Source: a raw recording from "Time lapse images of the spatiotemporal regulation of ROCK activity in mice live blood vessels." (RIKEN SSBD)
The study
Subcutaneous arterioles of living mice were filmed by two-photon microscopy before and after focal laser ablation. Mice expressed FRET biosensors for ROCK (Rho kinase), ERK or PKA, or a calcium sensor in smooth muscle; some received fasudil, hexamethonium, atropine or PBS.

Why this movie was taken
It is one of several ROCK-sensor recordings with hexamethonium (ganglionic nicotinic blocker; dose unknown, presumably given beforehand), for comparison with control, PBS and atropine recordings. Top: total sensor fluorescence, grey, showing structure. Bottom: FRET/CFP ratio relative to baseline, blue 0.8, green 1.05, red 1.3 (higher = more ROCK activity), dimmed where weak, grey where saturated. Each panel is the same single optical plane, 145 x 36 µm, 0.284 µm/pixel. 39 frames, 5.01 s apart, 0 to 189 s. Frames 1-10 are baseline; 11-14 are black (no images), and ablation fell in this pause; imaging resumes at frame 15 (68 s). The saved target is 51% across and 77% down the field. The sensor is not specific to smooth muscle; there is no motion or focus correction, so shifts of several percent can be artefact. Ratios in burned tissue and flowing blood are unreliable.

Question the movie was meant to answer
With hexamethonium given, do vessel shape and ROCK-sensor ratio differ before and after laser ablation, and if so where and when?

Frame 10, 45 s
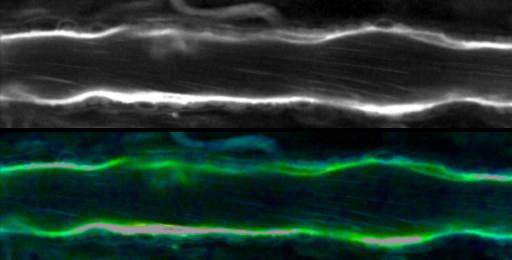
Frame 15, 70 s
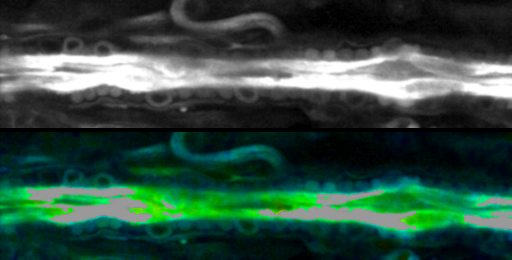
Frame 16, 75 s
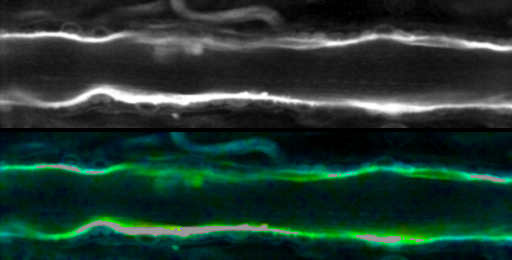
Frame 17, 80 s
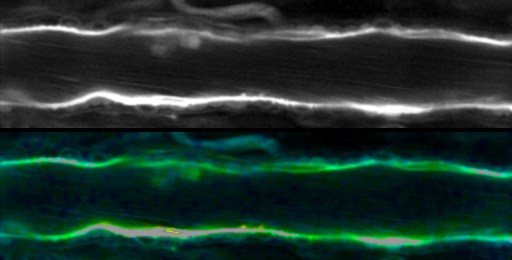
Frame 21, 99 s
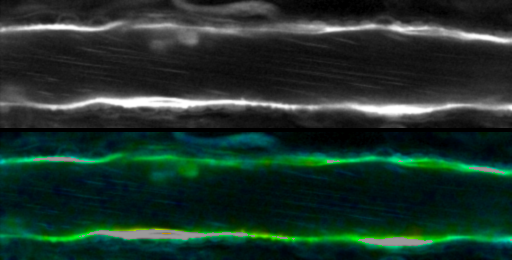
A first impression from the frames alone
Field-wide closure largely reverses within one 5 s interval and looks more like loss and return of pressure than active relaxation alone. Seen: at 70 s only slits and a small pocket of lumen remain along the whole field, and no flow streaks are visible. At 75 s a wide, nearly regular lumen is back with faint streaks, and by 80 s calibre is at or slightly above baseline with clear flow. Known: smooth muscle relaxation commonly takes several seconds or longer because myosin must be dephosphorylated. Inference: an upstream spasm or clamp-like event may have emptied this segment so that it recoiled, then reopened when pressure came back. Synchronous relaxation of coupled muscle after a brief depolarisation is the main alternative. Under hexamethonium, either would have to arise locally or by a route that bypasses ganglia. The onset is hidden by the black frames.

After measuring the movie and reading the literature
Artery found shut reopens within five seconds
After a laser shot, a small skin artery was found shut along most of its visible length and was almost fully open in the next picture five seconds later; other movies show similar closure with slower reopening, so this may be the quick end of an injury spasm, but the film cannot tell that apart from blood pressure being lost and returning.

What would decide the cause, calcium, pressure and an upstream view, is missing, and the onset fell in the black frames. The following is therefore a firm observation with an open mechanism.

Before ablation the arteriole is about 21 um across. In the first picture afterwards it is 11.6 um, and 69 of 82 sampled columns are closed. In the next picture the median lumen is 87% of baseline, then 110%, and finally 142%. Of the 69 closed columns, 65 reopened to at least 80% in one nominal 5 s interval; 4 did not. The result holds at five thresholds. A landmark above and one below move in opposite directions towards the vessel, 10 and 5 px, and return, which a focus or stage shift would not readily give; a third landmark could not be matched. Fixed contrast and smoothing cannot halve a vessel's outer diameter, though only one plane is seen.

Closure itself is not special: 4 of 5 other movies opened also resume with a closed or nearly closed vessel, over hexamethonium, PBS and atropine. The fifth, a control, is unreadable. Speed is unusual: one-interval reopening occurs in 1 of 56 columns in PBS and 0 of 68 in hexamethonium 8f, where 29 never reach 80%. Both show visible lesions, while this vessel has only small beads on its lower wall. A milder injury could explain the difference, but that is inference from one fast case.

The first reader argued that such speed points to pressure loss and return. It does not decide. Optogenetically constricted mouse brain vessels regain flow by 6.5 s, so muscle can relax on this scale, although that is not laser injury. A vessel held shut by tone may open abruptly whether tone falls or pressure rises. Elsewhere in the dataset reopening follows a local pattern. Here, reopening lags slightly within about 43 um of the target (0.82-0.83 against 0.98-1.07), a weak hint of local injury that vessel shape could also give.

Against my preferred spasm reading: the ROCK ratio does not step (1.000, 1.008, 0.997, with saturation); the fast opening is nearly simultaneous and not reproduced; overshoot and a thick rounded wall fit both explanations. Flow and lumen return in the same frame, and streak angles vary as much at baseline, so order is unreadable. I put spasm at about 55% and upstream pressure loss at about 30%.

The nearest opened paper, PMC9481242, reports widespread constriction on laser damage and fast recovery after optogenetic constriction. What is left as new is the one-interval reopening of one injured skin arteriole under hexamethonium. The source paper was not found.

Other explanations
(a) Upstream spasm or clamp-like loss of pressure, then return, with residual tone closing the segment (about 30%; can coexist). For: nearly simultaneous reopening over 145 um, 65 of 69 closed columns in one interval, unlike the two measured movies; closure below a pressure threshold is described (PMC12941644). Against: slight lag near the target; 8f and PBS reopen by local pattern; never directly tested, and lumen and flow return in the same frame so their order is unreadable. (b) Focus or stage shift (about 5%). For: landmarks do move. Against: two usable landmarks move in opposite directions, towards the vessel, and return; wall signal rises. (c) External squeezing by bubble or oedema (about 4%): none visible, tissue is pulled in. (d) True interval between frames 15 and 16 longer than nominal (about 6%): resumption is given as both 68 and 70 s and I cannot check the clock; this would reduce the speed, not remove the reopening.

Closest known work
Nearest opened: PMC9481242. Same: excessive laser power damages vessel walls and can cause widespread constriction, also in opsin-free mice; after optogenetic constriction, flow stops for about 2 s and is normal by 6.5 s. Differs: brain, no ganglionic blocker; the fast recovery there is after opsin stimulation and not shown for laser injury. Left as new: one skin arteriole going from closed to 87% of baseline lumen in one 5 s interval after ablation under hexamethonium. PMC12941644 (opened): review of arteriolar closure as a tone and pressure threshold; no imaging of this. PMC6169741 (opened): calcium spikes and constriction spread 3 mm at about 3 mm/s in isolated rat artery, but only with K+ channels blocked and L-type channels activated; spread of depolarisation alone was under 1.5 mm, still wider than this field. PMC7418934 (opened): depolarising spikes and vasospasm after loss of NO, isolated rat arteries. PMC3665593 and PMC11406265: abstracts only; laser injury of brain vessels, other outcomes.

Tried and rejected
Streak angle as flow clock: baseline already spans 3.4-15.8 deg and line noise biases frame 16. ROCK ratio as evidence of active contraction: no step found, wall saturated, so uninformative. Wall rounding and thickening as evidence against pressure loss: dropped, as tone closing a vessel at low pressure would give the same. Lumen threshold fails in 7c and 11f, judged by eye. Ring landmark mis-matched at frame 15. Frame 33 is a motion tear. Processing: a fixed contrast, gamma and smoothing cannot create a halved outer diameter, and counts hold over five thresholds, but smoothing can hide slits and only one plane is seen, so a lumen outside it is not strictly excluded; no averaging or excerpting by me affects the closed frame.

